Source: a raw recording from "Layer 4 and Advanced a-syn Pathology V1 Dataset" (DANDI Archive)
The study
Alpha-synuclein preformed fibrils, which seed Lewy-like aggregates, were injected into mouse primary visual cortex (V1), and neuronal calcium was imaged there in vivo months later. The collection was made to follow layer 4 activity (3-6 months after injection) and, in another mouse line, activity at an advanced stage of pathology.

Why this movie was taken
It is one of many runs, not chosen for its content. Live Scnn1a-Cre:GCaMP8s mouse 1161, 5 months after injection, spontaneous activity run; the file does not say whether this mouse got fibrils or was a control. Two-photon imaging of GCaMP8s, a calcium indicator mainly in layer 4 excitatory neurons; it brightens when they fire and does not label aggregates. Left: fluorescence, fixed contrast. Right: same field as dF/F above each pixel's 30th percentile in this clip, 0% (black) to +77% (white); fine speckle is noise, embossed edges are tissue motion. Raw rate 10 Hz, 4 raw frames averaged per movie frame (0.4 s), so faster events are blurred; 150 frames, 0-59.6 s, excerpted from a run of 3000 raw frames. Rigidly aligned (largest shift 4 px), smoothed; bleaching not corrected. Scale not recorded; orientation may be rotated or mirrored.

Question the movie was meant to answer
What spontaneous calcium activity, if any, do the labelled V1 neurons show during this minute, where and when?

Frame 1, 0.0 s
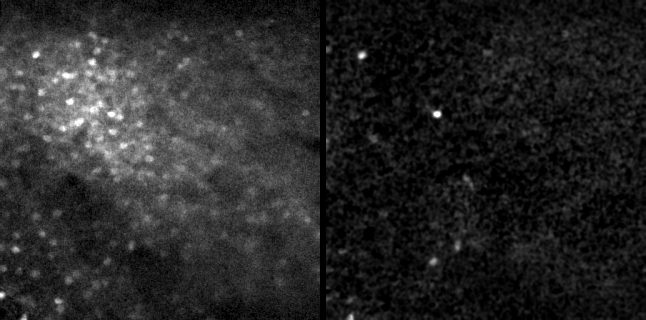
The labelled cells are mainly layer 4 excitatory neurons of V1, which in healthy cortex receive thalamic visual input and pass it to other layers, chiefly layer 2/3. Even without a stimulus, thalamic drive, recurrent synapses and arousal state make such neurons fire. Spikes open voltage-gated calcium channels, calcium binds GCaMP8s, and the soma brightens within tens of milliseconds, then dims more slowly as calcium is cleared. Fibril-seeded alpha-synuclein could alter this by disturbing presynaptic release or neuronal health, but this mouse's treatment is unknown and aggregates are unlabelled, so the minute can show activity, not its cause.

At the start the network is mostly quiet, with a few neurons active independently. Two somata are well above their own baselines, one within the densely packed labelled cluster and one at its outer flank; a few weaker ones rise in the sparser tissue below, and another at the field's border. Many cluster cells are bright in raw fluorescence yet flat in dF/F, so their brightness probably reflects indicator level or resting calcium rather than new firing. The diffusely labelled outer tissue, away from the cluster, shows no clear somatic transient. The dark gaps between cell groups are probably vessels or their shadows.

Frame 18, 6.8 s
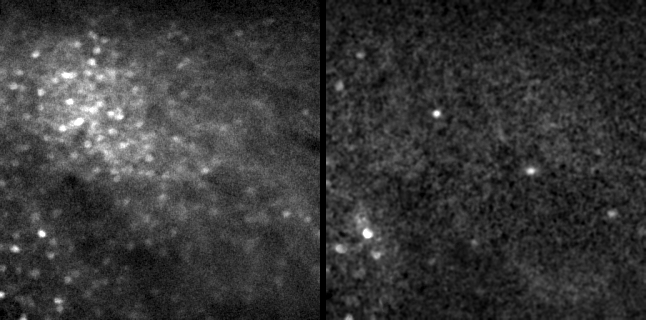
By 6.8 s the network has moved from scattered independent firing to a small burst of co-activity. In the sparse cell group across the dark gap from the dense cluster, one previously quiet neuron jumps at 6.4 s and is strong at 6.8 s, with weaker rises in close neighbours and a haze around them; another member of that group has already had its own bout, peaking near 4.0 s. Two distant somata beyond the cluster also brighten, and the diffuse signal lifts by about 14% across the field while cell outlines hold steady. That is probably neuropil, calcium in many axons and dendrites sharing input, perhaps from an arousal change, although a slight focus shift could add to it.

The cluster neuron stays high at every moment from 0 to 6.8 s. GCaMP8s normally dims within about a second, so this cell is probably firing repeatedly, though slow calcium clearance is possible. The flank neuron instead fades by 1.2 s, recovers to a peak near 5.2 s and weakens again, consistent with separate bouts. Most cluster cells remain flat.

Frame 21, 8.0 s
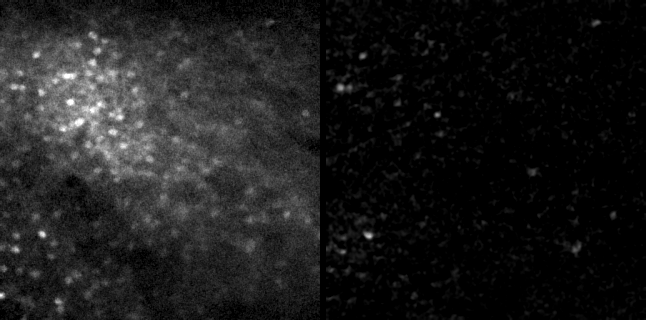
The co-active burst briefly spreads, then the diffuse calcium signal collapses as the tissue moves. By 7.2 s two adjacent somata farther out beyond the flank neuron brighten together, suggesting shared input, while the flank neuron itself is only weakly raised. The strongest neuron across the dark gap and the persistent cluster neuron remain high. The diffuse lift peaks at about 18% at 7.2 s, when cell outlines are still nearly steady, so calcium in labelled neuropil probably carries most of it.

At 7.6 s embossed edges around the cells across the gap show that the brain has shifted. By 8.0 s the signal has fallen almost everywhere, with somata and their surroundings returning together to about baseline. Shared input to axons and dendrites could have ended: calcium transients are particularly rapid in such fine processes and jGCaMP8 indicators report strong neuropil signals (PMC10060165). The movement may also have changed the focus, so the two causes cannot be fully separated here.

The active somata that remain above baseline probably still hold raised calcium. A soma in the sparse outer tissue stands out from 7.6 s, but it could be firing or simply entering the focal plane.

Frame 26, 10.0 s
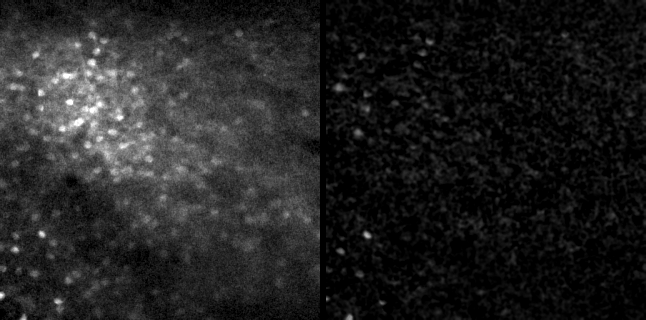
The co-active burst breaks up into individual firing. The diffuse signal stays near its baseline from 8.0 to 10.0 s with only slight fluctuation, so the shared lift is over. The persistent cluster neuron steps down between 7.6 and 8.0 s, lingers weakly and is nearly at baseline by 10.0 s. Movement may have sharpened the first step, but the continued decline after the tissue has settled means that its firing has probably stopped, with calcium cleared over the next two seconds or so.

The strongest neuron across the dark gap stays raised throughout, probably through continued firing. Of the adjacent pair beyond the flank, one soma remains raised while its neighbour fades by 8.4 s, so their joint activity was brief. The outer soma that appeared with the movement is lost by 8.8 s, leaving firing and focus unresolved.

Other neurons now rise: one cut by the field's lower edge from 9.2 s, though it could have shifted into view, and one lower on the cluster's flank from 9.6 s. Weak rises at the cluster's upper edge at 10.0 s are too new to call.

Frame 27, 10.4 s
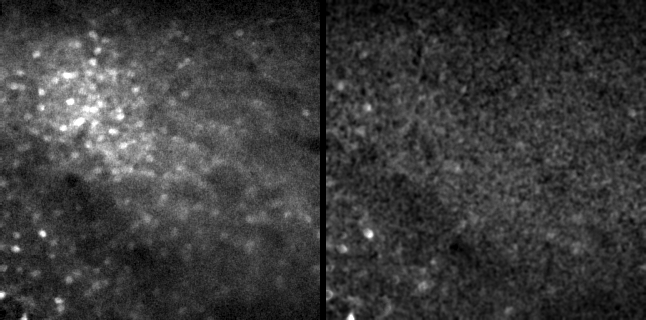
Calcium signal rises across nearly the whole labelled tissue within 0.4 s, by about 17%, probably because many axons and dendrites receive input together. Cells keep their positions and outlines, and cluster somata brighten along with their surroundings rather than dimming, so a movement is an unlikely main cause. No matching wave of strong somatic transients appears, so this is not a burst of layer 4 cell bodies. Such a split is known in visual cortex: in layer 2/3 of V1, neuropil fluctuations are far more coherent across the tissue than those of cell bodies (PMC5519560). Arousal or thalamic drive could supply the input, although a small change of focus along the optical axis cannot be excluded.

The probable vessel gaps look darker against the lift, but in proportion they brighten about as much, probably from scattered or out-of-focus neuropil light. The strongest neuron across the dark gap remains high, as does the soma cut by the field's lower edge. A soma on the flank side of the cluster stands out more, perhaps firing. The weak upper-edge rises are hidden in the lift, whereas the lower flank neuron is still raised.

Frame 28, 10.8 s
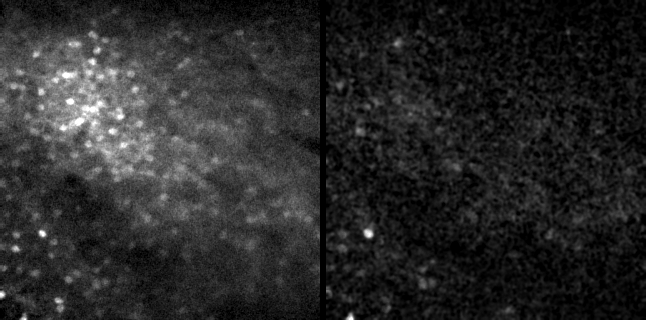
The tissue-wide calcium signal falls back within 0.4 s, from about 17% to about 8% above baseline, probably because the shared input to the neuropil has ended. Cell outlines stay where they were through both rise and fall, and somata and surroundings dim together, so neither direction needs a focal shift. A brief, uniform neuropil signal without a wave of somatic transients is compatible with synchronous input that leaves most layer 4 cell bodies below firing threshold, though this movie cannot show the input itself.

Activity is again confined to a few neurons. The strongest neuron across the dark gap stays high through both the lift and its collapse, so its raised calcium is probably real and sustained by repeated firing. The soma cut by the lower edge also stays bright, though it is less certain because a small displacement could change how much of it is seen. The flank-side soma that stood out at 10.4 s fades with the lift, as a brief transient or shared neuropil light would. One upper-cluster soma now stands out where weak rises appeared at 10.0 s, and may be firing. Most cluster neurons remain flat.

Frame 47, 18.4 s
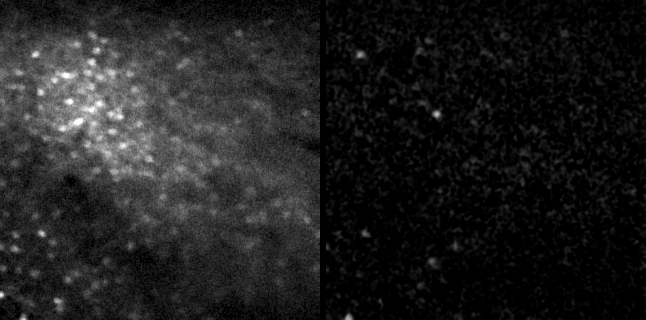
Layer 4 activity passes from one small set of neurons to another, without a network-wide somatic burst. The persistent cluster neuron, which had gone quiet at 10 s, returns weakly from 11.2 s, surges at 12.8 s and stays high through 17.6 s before dimming. Since GCaMP8s normally dims within about a second, it probably fires repeatedly for several seconds. The lower flank neuron peaks around 13.2 s and is nearly gone by 17.2 s. Beyond the dark gap, the strongest neuron weakens after 14.0 s, while another on the gap-facing side builds from 12.4 s to a peak around 15.2 s with a weaker neighbour, then fades by 18.0 s. The flank neuron rises sharply at 15.6 s and then declines. These staggered time courses suggest largely independent drive, though the neighbouring pair may share input.

Diffuse signal lifts again at 12.8 s, by about 14%, and more weakly at 16.0 s. Cells show some embossing at 16.0 s but little at 12.8 s, so shared neuropil input probably explains the first lift and movement may add to the second; strong somata stand out through both. The edge-cut soma drops out at 13.2-13.6 s and returns, so its firing is uncertain.

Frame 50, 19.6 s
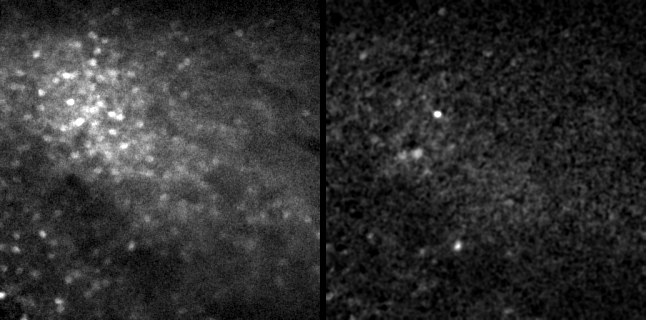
Layer 4 firing regroups into a small co-active set at 19.6 s. The persistent cluster neuron holds a weaker calcium signal from 18.4 to 19.2 s and then brightens sharply, so it has probably fired a fresh group of spikes before its calcium cleared. An isolated neuron across the dark gap, only faintly raised since its bout at 15-17.6 s, jumps in the same 0.4 s, and two adjacent somata in the lower cluster also rise, one already faint at 19.2 s.

Diffuse dF/F lifts at the same time, as it would if neuropil shared a brief input. A small tissue shift could add to it, and the dark spot beside the pair makes their rise less certain than the two strong somata.

The flank neuron fades towards baseline by 19.6 s. The edge-cut soma is lost by 19.6 s, perhaps leaving view.

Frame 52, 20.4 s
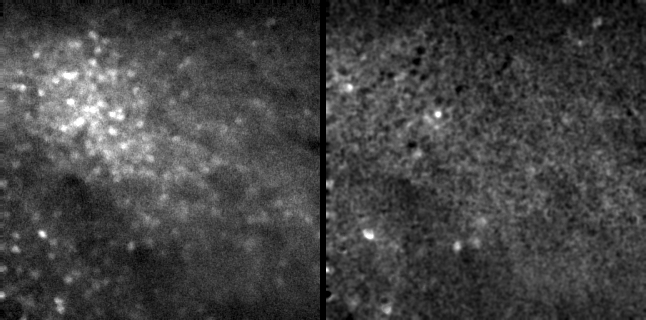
The small co-active set loosens over 0.8 s while calcium climbs through the labelled tissue. The isolated neuron across the dark gap dims steadily after its 19.6 s peak, as expected if a brief group of spikes has ended and calcium is being cleared. The persistent cluster neuron stays high to 20.0 s and is weaker at 20.4 s, so it may keep firing. One of the lower-cluster pair is lost by 20.0 s and the other fades beside a dark spot, leaving displacement as a possible cause of both.

The strongest sparse-group neuron rises from 20.0 s and is strong by 20.4 s, while one of the pair beyond the flank appears at 20.4 s; firing is plausible for both. The diffuse signal has built over 1.2 s, from about 10% at 19.6 s to about 21% at 20.4 s. Most bright cluster somata rise with it, though less than their surroundings, and look dark mainly by contrast. Shared neuropil input therefore probably makes most of the lift, with a small movement adding to it, because a minority of somata do dim and outlines soften.

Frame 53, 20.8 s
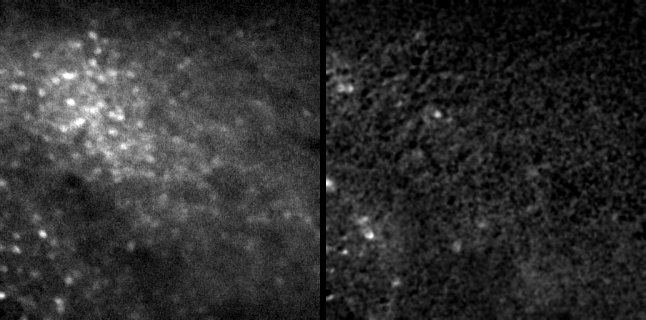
The diffuse calcium signal is halved across nearly all the labelled tissue within 0.4 s, probably because shared neuropil input is ending. Upper-cluster somata dim along with their surroundings instead of recovering, so their dark dF/F spots mostly vanish because the bright background around them has gone. Embossed edges show that the tissue has also shifted slightly, and a change of focus could add to the fall. Displacement remains a possible cause of the lower-cluster pair's brief signal.

A few neurons stay above baseline through the collapse. The persistent cluster neuron is weaker but distinct, and the strongest sparse-group neuron across the gap remains clearly raised, so both probably still hold calcium from recent firing. The pair beyond the flank trades brightness, one soma dimming as the other appears, and a soma at the field's border brightens; firing is possible, but the embossing makes these changes uncertain. The isolated neuron across the gap keeps fading, as expected if its spikes have ended.

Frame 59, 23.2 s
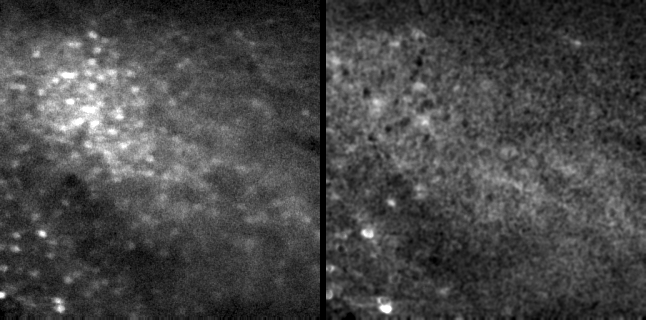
Layer 4 firing moves to new neurons before the whole tissue lifts again. The persistent cluster neuron fades from 21.2 s and is nearly at baseline by 22.0 s, probably because its firing has ended. The strongest sparse-group neuron follows, nearly reaching baseline by 22.0-22.4 s. Two other neurons then fire close together: one on the cluster's side facing the outer tissue appears at 22.0 s and peaks at 22.4 s, when an upper-cluster neuron jumps from baseline. The first fades within 0.4 s while the second stays high to 22.8 s, so they may share input but not the same spike train. Both look like genuine transients, as diffuse signal is still low.

Diffuse dF/F rises at 22.8 s and reaches about 24% by 23.2 s. Cluster somata brighten too, by about 21%, and look dark mainly against their brighter surroundings, which favours shared neuropil input. Cell outlines soften at 23.2 s, so a small movement probably adds to it. The strongest sparse-group neuron and a lower-border soma brighten strongly with this lift; renewed firing is likely, but displacement may exaggerate it.

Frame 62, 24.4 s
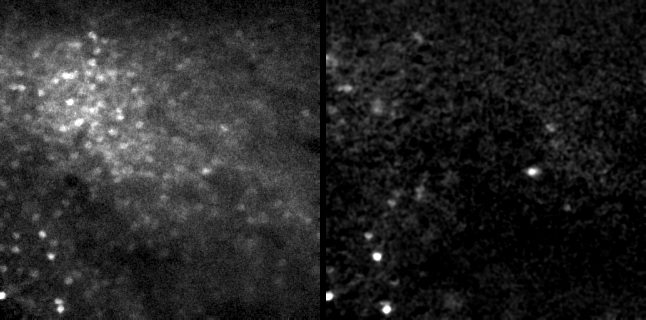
Several layer 4 neurons fire separately as the diffuse lift runs its course. In the sparse group across the dark gap, the neuron already rising stays strong to 24.0 s, when a near neighbour that jumped from baseline at 23.6 s is still climbing. The first weakens by 24.4 s but the neighbour stays high, so they may share input yet follow different spike trains. Movement could exaggerate their onset, but the neighbour's signal outlasts the lift, which favours real firing.

A neuron in the sparsely labelled tissue outside the dense cluster, also active at 6.8 s, appears abruptly at 24.0 s and remains strong at 24.4 s, also visible in raw fluorescence. It is probably a burst of spikes, as its surroundings are falling. Two faint somata beside it are too weak to call.

Diffuse signal stays above 19% for 1.2 s, from 23.2 to 24.0 s, and then drops to about 5%. Cluster somata fall with their surroundings instead of regaining brightness, so shared neuropil input ending is at least as plausible as refocusing. The lower-border soma stays high, strengthening the case for its firing, whereas a soma at the side border disappears at 23.6 s and returns, probably by displacement.

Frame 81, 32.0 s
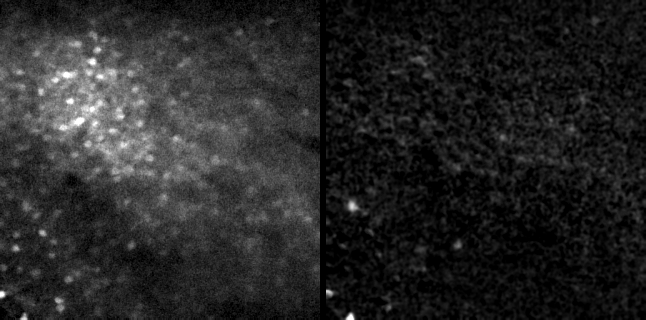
Layer 4 firing thins out, passing from one neuron to another until the network is almost silent at 30.8 s. The diffuse signal first falls to about 12% below its usual level at 25.6 s, a quiet spell for the neuropil too, although focus or blood absorption could deepen it. The outer-tissue neuron dims by 25.6 s and is nearly gone by 26.8 s, as expected when a spike burst ends and calcium is cleared. The sparse-group pair across the dark gap swaps roles: the neuron that had weakened recovers from 25.2 s and stays high to 28.0 s, probably by firing again, while its neighbour fades. This supports separate spike trains. The lower-border soma also declines.

A neuron below the cluster is raised from 27.2 to 28.0 s, then the isolated neuron across the gap jumps to a peak at 28.8 s and a sparse-group soma stands out at 29.6 s. Diffuse signal lifts then without clear embossing, so shared neuropil input is plausible, though focus remains possible.

By 32.0 s another sparse-group neuron is strongly raised, probably firing. The edge-cut soma also brightens, but beside a blank alignment corner, so it may have shifted into view.

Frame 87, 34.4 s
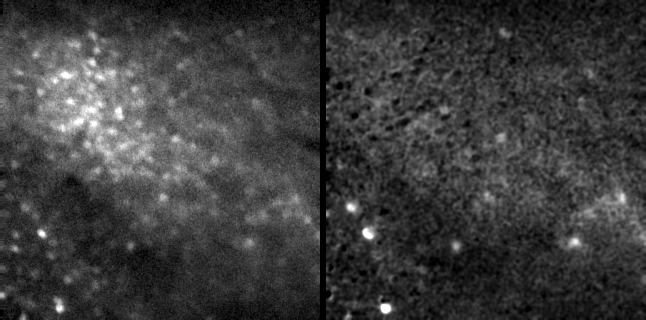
Layer 4 firing builds up again from near silence, first in single neurons and then in a new outer group. The isolated neuron across the dark gap jumps at 32.4 s, stays high to 33.6 s and then fades while its surroundings brighten, so its firing has probably stopped. The sparse-group neuron active at 32.0 s stays raised throughout, probably firing repeatedly, and the lower-border soma joins from 32.4 s. The edge-cut soma dims sharply at 33.2 s and flickers back, consistent with displacement.

From 33.6 s two neurons in the outer tissue, away from the cluster, strengthen together as the diffuse signal lifts by about 14% with cell outlines steady. Shared input to these cells and to the wider neuropil would explain both. By 34.4 s a local haze surrounds one of them, probably calcium in nearby axons and dendrites. Only then does the cluster smear, which shows movement; it may exaggerate the haze and the lift, now about 18%, but did not start them. The strongest sparse-group neuron, faint at 34.0 s, surges at this moment; its brightness in raw fluorescence makes firing likely, but its size is uncertain.

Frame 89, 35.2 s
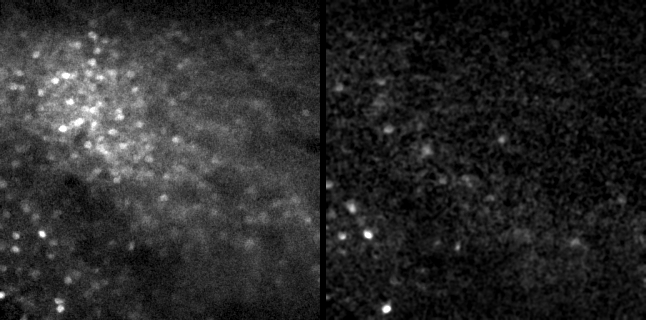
The outer-tissue pair falls quiet as the shared calcium lift dies away, leaving most strong signal in the sparse group across the dark gap. Both outer neurons are still raised at 34.8 s but faint by 35.2 s, as expected if their shared bout has ended and calcium is being cleared. The haze beside one shrinks and then disappears. The wider lift shrinks over 0.8 s, from about 18% to about 7%, as the smeared cell outlines sharpen by 34.8 s. Much of it outlasts the smear, so neuropil calcium probably carries most of the lift and movement only part.

A neuron on the side of the cluster facing the outer tissue stands out most at 34.8 s against falling surroundings, then weakens, probably after a brief spike burst. The strongest sparse-group neuron, which surged during the shift, remains strong, as does the lower-border soma, which strengthens the case for real firing in both. Another sparse-group soma appears at 35.2 s with several weak cluster somata; these may be firing, but refocusing could also reveal them.

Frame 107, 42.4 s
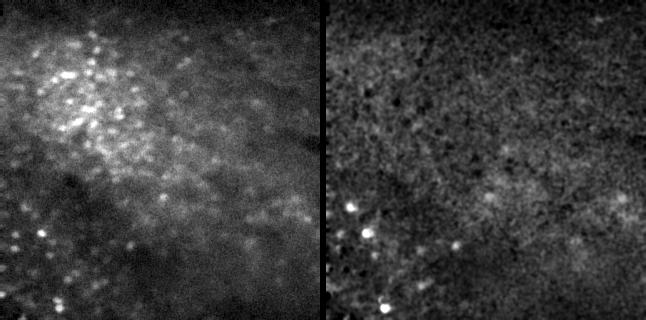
Layer 4 activity almost stops, then rebuilds in two waves before the tissue moves again. By 36.4 s only fading calcium remains in the sparse group across the dark gap, and the lower-border soma is being lost, so those bouts have probably ended. The gap-facing neuron of that group, which had its own bout around 15 s, jumps at 37.2 s, stays strong to 40.0 s and falls to about half by 42.4 s. The slow decline suggests dwindling repeated spikes. As it fades, the lower-border soma returns by 39.6-40.0 s and two sparse-group neurons recover, strong at 42.4 s, so activity is handed on locally.

Diffuse signal rises to about 11% at 39.6 s, collapses to about 6% below baseline at 40.4 s, then climbs steadily to about 15% at 42.0 s with cell outlines steady. Two separate rises, strongest in the outer tissue, suit episodes of shared neuropil input, perhaps with changing arousal, though focus drift remains possible. The last step, to about 18% at 42.4 s, comes with slight smearing of cluster cells, so movement probably adds to it and to two outer somata that stand out within local haze.

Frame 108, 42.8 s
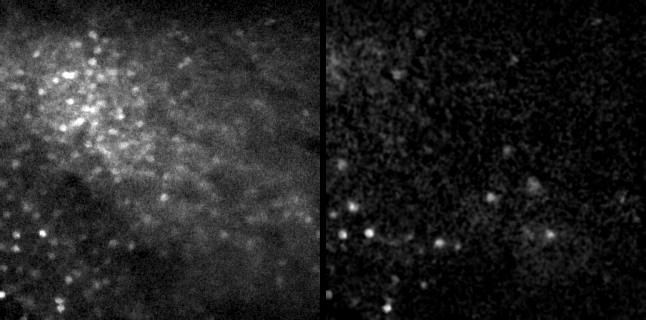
As the diffuse calcium signal collapses, a small set of separately active layer 4 neurons stays visible. Diffuse signal falls from about 18% to about 4% across almost the whole tissue within 0.4 s. Cluster somata dim with their surroundings, and their dark spots vanish because the background falls, so the end of shared neuropil input is a likely cause; cells also shift slightly, and refocusing may contribute.

Of the two outer somata that stood out at 42.4 s, the one nearer the cluster stays raised, which favours real firing. The farther one nearly disappears with its haze, so displacement or the end of a brief bout could explain it. Another outer soma rises from baseline against falling surroundings and is visible in raw fluorescence, probably a fresh spike burst; a broader patch nearby could be an out-of-focus soma or local neuropil.

Across the dark gap, a neuron near the isolated neuron jumps while the isolated neuron fades, suggesting separate spike trains. The two strong sparse-group neurons and the lower-border soma stay high, supporting genuine firing, although one of the pair weakens.

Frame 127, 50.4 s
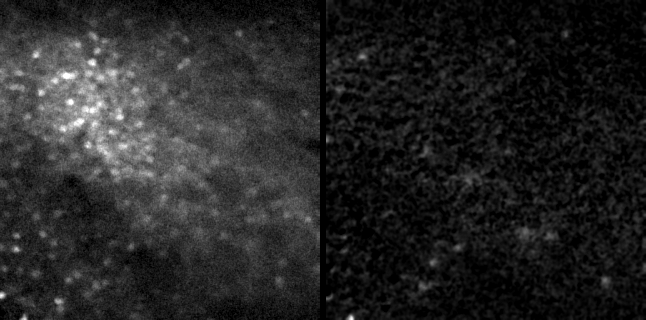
Most layer 4 firing stops together, and only a weaker set of neurons takes over. By 44.0 s the gap-facing neuron and one of the strong sparse-group pair are dim, the other is almost lost and so is the lower-border soma. Their spike bouts have probably ended, though a focus shift may deepen the near-blank dF/F. Diffuse signal lifts at 44.4-45.2 s without clear dark cluster spots, disappears by 46.0 s, and returns briefly at 47.2 and 48.8 s. Brief shared neuropil input could explain this pulsing, as could slight focus drift. The gap-facing neuron rises again at 44.4-45.2 s, so its silence was short.

A neuron in the far outer tissue has a weak bout at 45.2-45.6 s, dips by 46.8 s, then peaks at 47.6-48.0 s and declines by 50.0 s, probably through several seconds of spiking. One neuron at the cluster's lower edge rises by 47.2-48.0 s and a nearby one by 49.2 s; both then fade, so they may share input but start separately. The flank neuron also rises modestly at 49.2 s.

The edge-cut soma is bright again from 44.0 s, but a small displacement could have brought it into view.

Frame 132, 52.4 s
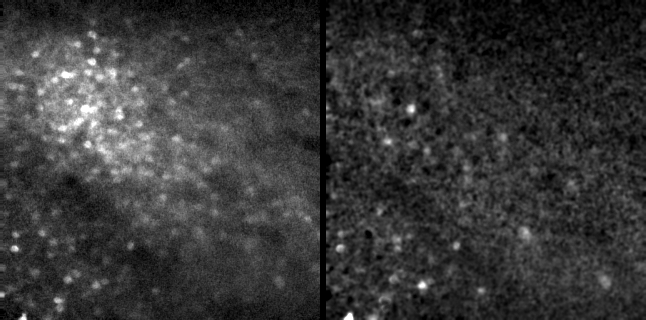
Layer 4 falls almost silent, then several neurons fire again as the diffuse signal climbs. At 50.8-51.2 s dF/F is nearly blank apart from a few faint somata and the bright edge-cut one. Diffuse signal returns gradually from 51.6 s and reaches about 15% at 52.4 s, when dark cluster spots first appear. As before the 42.4 s lift, this order suits shared neuropil input, perhaps from arousal preceding movement, though slow focus drift remains possible.

The gap-facing sparse-group neuron, only faint for the previous two seconds, jumps at 52.0 s with a local haze and stays strong at 52.4 s, so it has probably fired a burst of spikes before any shift. The isolated neuron there, weakly raised throughout, also strengthens. An outer-tissue soma that was faint in the quiet spell recovers. A cluster neuron rises abruptly at 52.4 s and brightens in raw fluorescence; firing is likely, but displacement may exaggerate it and the weaker cluster rises alongside.

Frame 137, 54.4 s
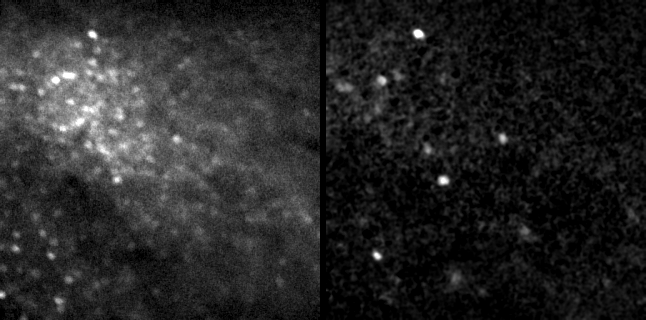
Layer 4 neurons are recruited one after another into one of the largest sets of strong somatic transients so far. An upper-edge cluster neuron begins to rise at 52.4-52.8 s and surges by 53.6 s. A neuron on the side of the cluster facing the outer tissue is already rising at 52.4-52.8 s and jumps at 53.2 s; a pair beyond the flank brightens at about the same time. A lower-edge cluster neuron and a sparse-group neuron across the dark gap rise together at 53.6 s and stay strong to 54.4 s. Another cluster neuron strengthens through 54.4 s. Onsets spread over more than a second suggest a shared rise in drive, perhaps arousal or recurrent input, with separate spike trains.

Embossing at 53.2 s shows movement, but the strongest somata stay high and bright in raw fluorescence as the diffuse signal falls by 54.4 s, so their firing is probably real. That fall could be neuropil input ending or refocusing.

The gap-facing neuron that burst at 52.0 s fades by 53.2 s. The cluster neuron that jumped at 52.4 s declines over about two seconds, as a brief spike burst would, though displacement could have exaggerated its onset. The edge-cut soma vanishes by 53.6 s, probably leaving view.

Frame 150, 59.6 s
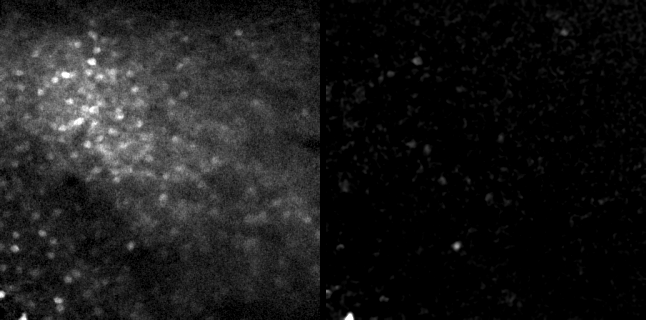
The co-active set winds down cell by cell, and layer 4 ends the minute nearly quiet. The sparse-group and lower-edge neurons dim by 55.2 s, while the neuron on the cluster's side facing the outer tissue strengthens and stays high to 56.0 s, probably by continued spiking. Another cluster neuron peaks again at 56.0 s. These two and the upper-edge neuron outlast the collapse in diffuse signal at 56.4-56.8 s, then fade to near baseline by about 58.0 s, as expected once firing ends and calcium is cleared.

The preceding lift at 56.0 s is strongest in patches of outer tissue below the cluster, which suits local neuropil input, although embossing near the lower border means movement probably contributes. The lower-border soma brightens then but is almost lost by 56.8 s, so its firing is uncertain.

The isolated neuron across the gap rises by 58.0 s, peaks at 58.8 s and weakens, probably after a brief spike bout. The edge-cut soma's return fits displacement into view. Across the minute, firing is sparse and staggered, with no clear network-wide somatic burst; these data cannot link that pattern to alpha-synuclein.

